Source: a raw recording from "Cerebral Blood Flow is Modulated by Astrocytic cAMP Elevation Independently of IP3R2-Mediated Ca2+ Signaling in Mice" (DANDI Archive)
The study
The authors ask whether raising cAMP in mouse cortical astrocytes, which wrap brain blood vessels, changes vessel diameter, and whether this needs calcium release through the IP3 receptor type 2. bPAC, a bacterial enzyme that makes cAMP under blue light, is expressed in astrocytes by AAV.

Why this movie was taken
It is one of a set of recordings of bPAC and control mice given a 25 ms blue-light pulse. This is a bPAC male, about 10 weeks old, under ketamine-xylazine. Somatosensory cortex is seen from above by one-photon macroscope; albumin-mScarlet labels plasma, so surface vessels are bright. Astrocytes and cAMP are not shown. Left: fluorescence. Right: smoothed change from the first 18 s, -5% (black) to +5% (white), mid-grey none. Bright lines along both walls mean widening, dark lines narrowing; one bright and one dark wall means movement. Slow, even brightening of all vessels can be background bleaching. The clip is an excerpt, 0 to 119.2 s, 0.8 s per frame (4 raw frames averaged). The pulse is expected at about 19 s, from the other recordings; it is not stored or clearly visible here. Sideways shifts and broad brightness changes were corrected. Scale not recorded.

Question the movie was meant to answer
Does the diameter of any surface vessel change after the light pulse, and if so which vessels, in which direction, when and for how long?

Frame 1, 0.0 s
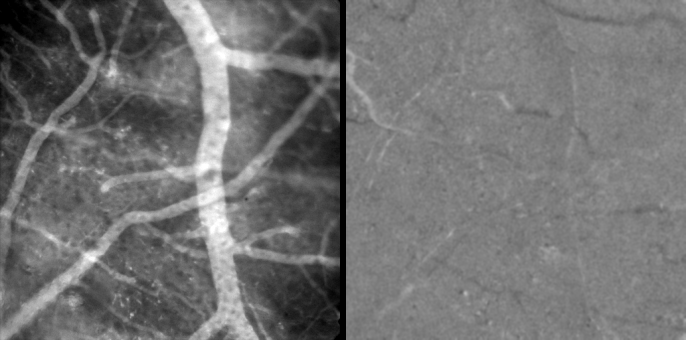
The system is the pial circulation on the somatosensory cortex, where arteries set blood supply and veins drain it. Arterial smooth muscle holds a partly contracted tone, so these vessels can widen or narrow quickly, whereas the thin-walled veins change calibre less. Albumin-mScarlet marks the plasma, so each vessel appears as its blood-filled lumen. The broad trunk that collects short side branches is probably a vein, and the narrower, smooth-edged vessel crossing it diagonally toward the lower left is probably an artery, judging from shape alone. The astrocytes, whose endfeet lie against vessels within the brain, are unseen. A blue pulse expected near 19 s should make bPAC raise their cAMP, testing whether that signal alters tone, through messengers this recording cannot identify.

At present the vessels are at rest under anaesthesia, before the pulse. The change map is mostly neutral, and no major vessel shows strong paired lines. Faint bright edges beside the crossing vessel and the long left-hand vessel suggest slight spontaneous calibre fluctuation about the baseline average. A few fine vessels are brighter or darker along short stretches, perhaps because red cells displace varying amounts of plasma. Any light response must exceed this resting variability.

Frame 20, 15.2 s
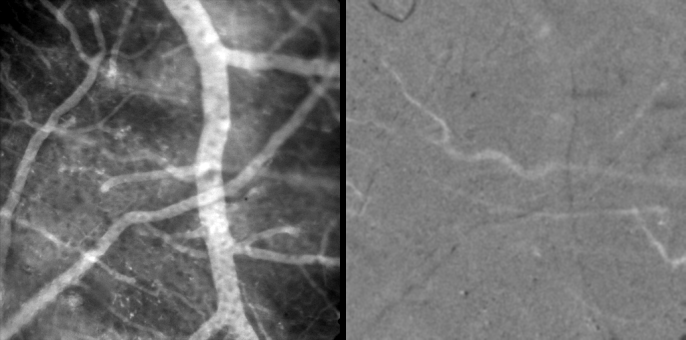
The pial circulation is still at rest before the expected pulse, and what varies most is blood composition in the small vessels rather than calibre. A thin winding vessel that passes across the broad trunk dims along much of its length at 2.4 s, brightens strongly at 10.4 s, dims again by 12.0 s and is bright once more at 15.2 s. Reversals within one or two seconds are too fast for smooth muscle and fit uneven mixtures of red cells and plasma passing through. Each change begins in the thin twigs at one end and reaches the thicker stretch beyond the trunk about 0.8 s later, so blood runs from twigs into a stem. The bright stretch at 15.2 s continues from a different side branch than at 10.4 s, so inflows converge. Both features make this vessel a venule.

The probable artery and the left-hand vessel drift narrower by only about 1% of their width, and the broad trunk by less. Neither sustained widening nor sustained narrowing is present, so resting arterial tone appears nearly stable.

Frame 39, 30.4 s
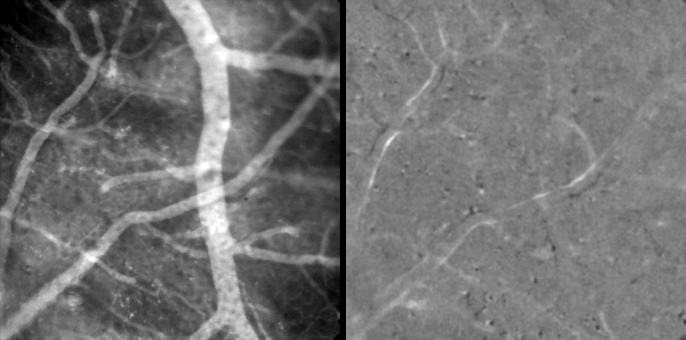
About 11 s after the expected pulse, the diagonal and left-hand vessels begin to widen slightly together. The diagonal vessel carries a bright streak along one wall at 20.0 s, loses it by 22.4 s and regains it at 30.4 s. The left-hand vessel has a streak from 25.6 s, stretching along most of its length and into its two upper branches by 30.4 s. These streaks lie on the walls, not inside the lumen, and they strengthen at the same moment in two separate vessel trees. Unmixed plasma streams would not do that, whereas a shared relaxation of arterial muscle could. Averaged along both trees the width reaches nearly 2% above rest at 30.4 s, but it grows mainly at one wall, so some movement is probably mixed in. The trunk does not widen, which supports calling it a vein and the other two arteries.

The winding venule brightens strongly at 23.2 s and again at 27.2 to 28.0 s, as briefly as before the pulse, so its blood mixing has not changed. The arterial widening has only just appeared, and whether it lasts is not yet known.

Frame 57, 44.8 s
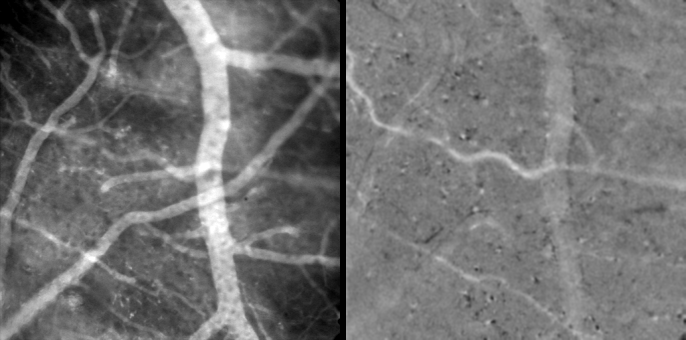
The two arteries complete a small swing of calibre, while the winding venule keeps flickering. The diagonal and left-hand vessels stay about 1.5 to 2% wide until roughly 34 s, fade back by 37 s, and by 38 to 41 s are narrower than at rest, by about 0.5% in the diagonal and 1.6% in the left-hand vessel. They then return slightly above rest near 43 s. Arterioles are known to wax and wane like this spontaneously, at 0.04 to 0.13 Hz, while venules scarcely change (PMC12096159), so vasomotion is the likeliest explanation. The widening comes 11 to 15 s after the expected pulse, but its quick reversal means no new calibre is held.

The winding venule is bright at 34.4 to 36.0, 38.4, 42.4 and 44.8 s and low near 40 s, each rise lasting one to three seconds. That is too brief and irregular for vasomotion and matches its behaviour before the pulse. The finer vessel crossing the diagonal one strengthens from 34.4 s and is clearest at 40 to 42 s. A dark line along one wall near the diagonal vessel's bend persists without a partner, probably slight displacement. The trunk's lumen brightens evenly, without widening.

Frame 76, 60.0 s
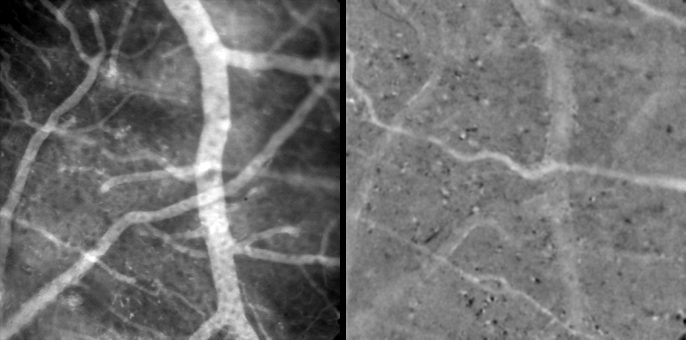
The arteries swing together through their deepest narrowing yet and then widen again. At 48 to 50 s dark lines run along walls of the diagonal and left-hand vessels, which are then about 1.3 and 1.8% narrower than at rest. By 54 to 59 s both are about 1% wider than at rest. The whole of both trees moves in step, as it would if arterial tone or blood pressure drove it. The trunk narrows at the same moment by a smaller fraction, so a slight focus change may add to it. This is about 30 to 40 s after the expected pulse, and the arteries oscillate rather than settle.

The winding venule carries its strongest plasma signal so far at 48.0 s, having been weak beyond the trunk at 47.2 s, and is near baseline at 49.6 to 51.2 s. The signal appears in the twigs first, reaches the stretch beyond the trunk at 48.8 s as the twigs fade, and so shows blood draining toward the thicker end. Further plasma-rich stretches pass at 54.4, 56.8 and 60.0 s. The finer vessel is bright at 47 to 53 s, weak at 56 to 58 s and bright again from 59 s, out of step with the winding one, so its blood comes from a separate inflow.

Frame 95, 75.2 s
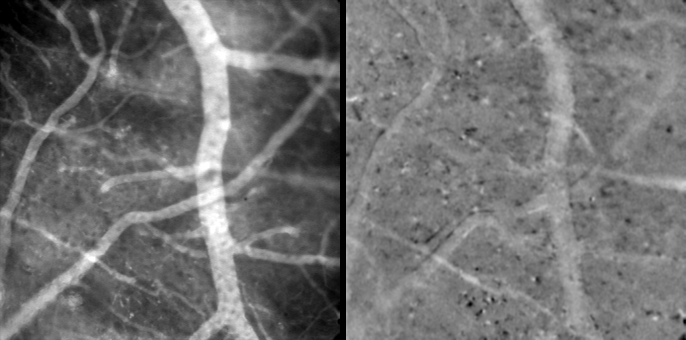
The arteries pass through another cycle, so by 56 s after the expected pulse neither has held a new calibre. The diagonal and left-hand vessels are about 0.6 to 1% narrower than at rest at 62 to 66 s and about 1% wider at 68 to 73 s. Successive swings have taken roughly 11 to 22 s each, within the range of spontaneous arteriolar vasomotion, and they remain smaller than the widening at 30 to 34 s. At the diagonal vessel's bend one wall brightens strongly at 70.4 to 72.8 s and the opposite wall darkens. That signal lies on the wall itself, so the artery probably shifts sideways there while it widens a little.

The winding venule carries plasma-rich blood along most of its length until about 69 s and is low at 69.6 to 72.8 s. It then refills from its twigs, bright across the trunk at 74.4 s. At 75.2 s only the stretch beyond the trunk is still bright, because that is the downstream tail of the passing stretch. The finer vessel weakens at 67.2 to 68.0 s and strengthens at 70.4 to 72.8 s while the winding one is low, so the two receive separately varying inflows rather than one shared drive.

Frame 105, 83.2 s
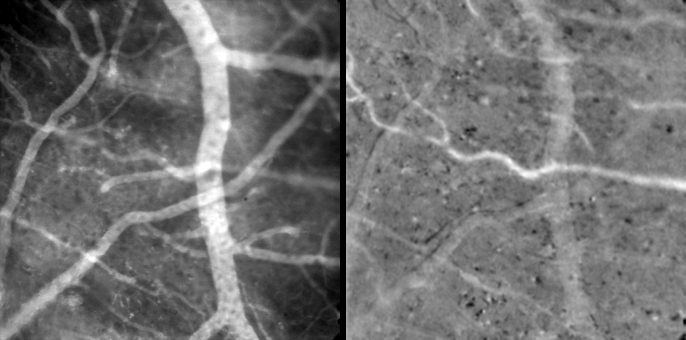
The winding venule receives its longest and strongest run of plasma-rich blood so far, about 60 to 64 s after the expected pulse. A first stretch fills the twigs at 76.0 s and has moved beyond the trunk by 76.8 s. After a dip at 77.6 s, signal returns and strengthens to 83.2 s. A side branch joins at 81.6 s, and the finer twigs past the left-hand vessel are bright as well, so several inflows happen to carry few red cells together and add up in the stem they share. Spread from twigs to stem within a second is blood movement, which muscle relaxation along the wall would not produce so fast.

Several thin vessels near and beyond the upper trunk also brighten at 82.4 to 83.2 s, suggesting a brief fall in red-cell content over a wider area, while the finer vessel stays about as bright as before. The arteries move the other way: slightly wide at 77 to 80 s, they are slightly narrow, by less than 1%, by 83 s. The plasma signal therefore does not report arterial dilation. The trunk shows no paired edges. Nothing in this interval marks a response to cAMP.

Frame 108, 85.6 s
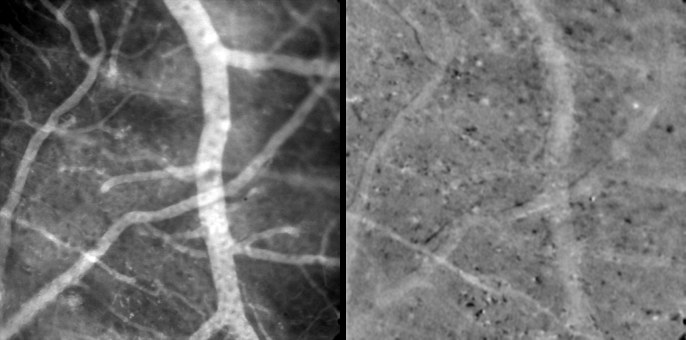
The winding venule's plasma-rich stretch washes out within about 2.4 s, and the order shows which way the blood runs. The fine twigs past the left-hand vessel begin to fade at 84.0 s and are below baseline by 84.8 s. The stretch up to the trunk is weak by then and near baseline at 85.6 s, and the thicker end beyond the trunk fades last, keeping a faint trace. Red-cell-rich blood entering the twigs and flowing into the stem would do exactly this. The same twig-to-stem delay of about 0.8 s was present before the pulse, so smooth muscle re-contracting from the small branches is not needed.

Thin vessels around the upper trunk also fade by 84.8 s, suggesting a shared change in red-cell content. The finer vessel strengthens meanwhile, which argues against a focus shift alone. The diagonal artery shows a bright line near the trunk beside a dark opposite wall, probably slight sideways movement. The diagonal and left-hand arteries are about 0.5% narrower than at rest, within their resting variation, so no light-driven calibre change is present.

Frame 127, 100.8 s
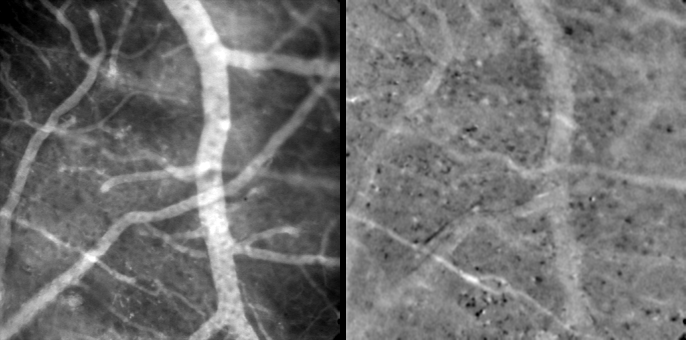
The arteries grow quieter, about 67 to 82 s after the expected pulse. The diagonal and left-hand vessels still fluctuate, but along both trees the average stays within about 0.6% of their resting width, so no delayed dilation has developed. The trunk shows no sustained paired edges either.

The winding venule keeps switching between plasma-rich and cell-rich blood. It is bright from beyond the trunk partway toward the left-hand vessel at 88.0 s, near baseline at 89.6 s, bright along its whole length at 92.8 to 96.0 s, low at 98.4 s and partly back by 100.8 s. Nearly whole-length reversals within 2.4 s are too quick for smooth muscle. At 90.4 s a side branch near the left-hand vessel shows faintly while the main vessel is low, and at 96.0 s both are bright, as expected when separate inflows vary independently.

The finer vessel is bright at 88.8 to 90.4 s, dips at 91.2 s and then climbs to its strongest signal at 98.4 to 100.8 s, where it splits around a small loop. Its band fills the lumen without paired edges. It has brightened gradually since before the pulse, so a lower red-cell content, with some background bleaching, explains it better than widening.

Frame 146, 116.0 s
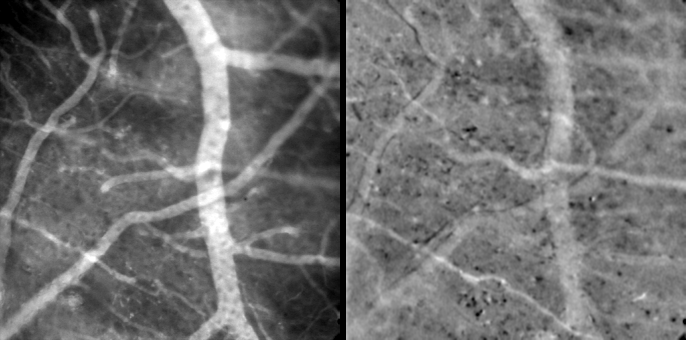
The arteries rest slightly narrow toward the end of the recording, about 85 to 97 s after the expected pulse. From 104 to 116 s the diagonal and left-hand vessels average about 0.5 to 1% below their resting width, and a dark line lies along one wall of the left-hand vessel from 105.6 s. A change this small, clearer at one wall than the other, could be mild tone or slight displacement. It is the opposite of a late dilation. The trunk's calibre shows no new change.

The winding venule passes several more plasma-rich stretches, peaking at 102.4, 106.4, 111.2 and 113.6 s with dips at 104.0 and 108.0 s, so intervals of about two to five seconds are typical. At 105.6 s it is most intense near the left-hand vessel while still weak beyond the trunk, which brightens a frame later, as blood moves downstream. By 116.0 s the stretch at the left-hand vessel has faded, a different thin branch is bright instead, and the trunk end stays strong. Alternating inflows of differing haematocrit joining in a venule account for this.

The finer vessel, bright until 111 s, dims by 113.6 s and only partly recovers.

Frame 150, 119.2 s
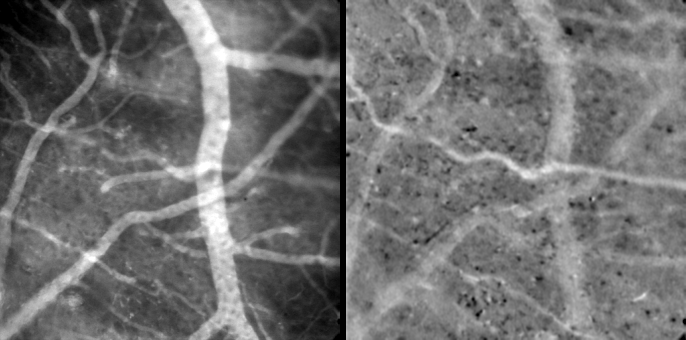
The winding venule refills with plasma-rich blood, and the order of events again shows blood passing from its twigs into its thicker end. At 116.8 s the twigs at the left-hand vessel and the neighbouring thin branch are bright while the stretch beyond the trunk weakens. By 117.6 s that stretch is stronger and the thin branch has faded. The dimmer stretch moves from twigs toward the thicker end within about 1 s, as red-cell-rich blood would when inflows alternate. The finer vessel fades to short remnants by 119.2 s.

The diagonal and left-hand arteries widen in the last two seconds, by about 2% from their preceding low. Their dark wall lines fade by 118.4 s and both lumens brighten, while the trunk changes much less. This is the same size as the swing at 30 to 34 s, so the arteries were still varying spontaneously about 100 s after the expected pulse. The recording ends before showing whether this widening lasts.

No vessel has held a new calibre. A response smaller than the arteries' own swings of about 2% remains possible.

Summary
Pial arteries set cortical blood supply through smooth-muscle tone, while thin-walled veins drain it. Albumin-mScarlet shows their plasma-filled lumens, so brightness depends on both calibre and haematocrit. The broad trunk is probably a vein. The diagonal and left-hand vessels are probably arteries, because their widths swing together while the trunk's changes less.

Both arteries widened by about 1 to 2% at 30 to 35 s, were narrower than at rest at 38 to 41 s and most at 48 to 50 s (about 1.5%), and were wide again by about 1% at 54 to 59 and 68 to 73 s. They then varied less, rested slightly narrow at 104 to 116 s and widened by about 2% in the last two seconds. The winding narrow vessel flickered throughout, before and after the pulse, with changes running from its twigs into its thicker end in about 0.8 s. It is a venule carrying alternating plasma-rich and cell-rich blood. The finer vessel brightened gradually until 111 s, then dimmed. All large lumens brightened slowly and evenly.

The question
The movie answers this partly. No surface vessel holds a new diameter through 119.2 s, about 100 s after the expected pulse. The diagonal and left-hand vessels show a small, brief widening 11 to 15 s after the pulse, mainly at one wall, which reverses by 38 s; the trunk does not widen. I cannot attribute it to light. Similar swings follow for the rest of the recording, with one as large at 118.4 s. Another recording of the same mouse shows no matching widening at 30 to 35 s. The winding vessel's brightening is not dilation: it was present before the pulse, and thin converging vessels in a control mouse flicker in the same way. One trial, a short baseline, no stored pulse time and unseen cAMP leave a response of less than about 2% possible.

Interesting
1. The diagonal and left-hand trees change width in step, with swings of roughly 11 to 22 s. Spontaneous arteriolar vasomotion at 0.04 to 0.13 Hz, with little change in venules, is known in awake mice (PMC12096159). I am moderately confident; the trunk follows weakly, so blood pressure or focus may contribute. Two-photon diameter scans with blood-pressure recording would decide.

2. The winding venule shows blood composition changing every few seconds, and its inflowing branches vary independently. I am confident of the cycling and the flow direction. It passes across both an artery and the trunk, so it may lie in the overlying meninges, out of reach of astrocyte endfeet; that is a guess, and depth-resolved imaging would test it.

3. The widening at 30 to 35 s is the best candidate for a light response, yet blue light alone can dilate arterioles in mice without light-sensitive proteins, at sufficient energy (PMC5290324). Repeated pulses in bPAC and control mice, with longer baselines, would show whether it follows the pulse and needs bPAC.

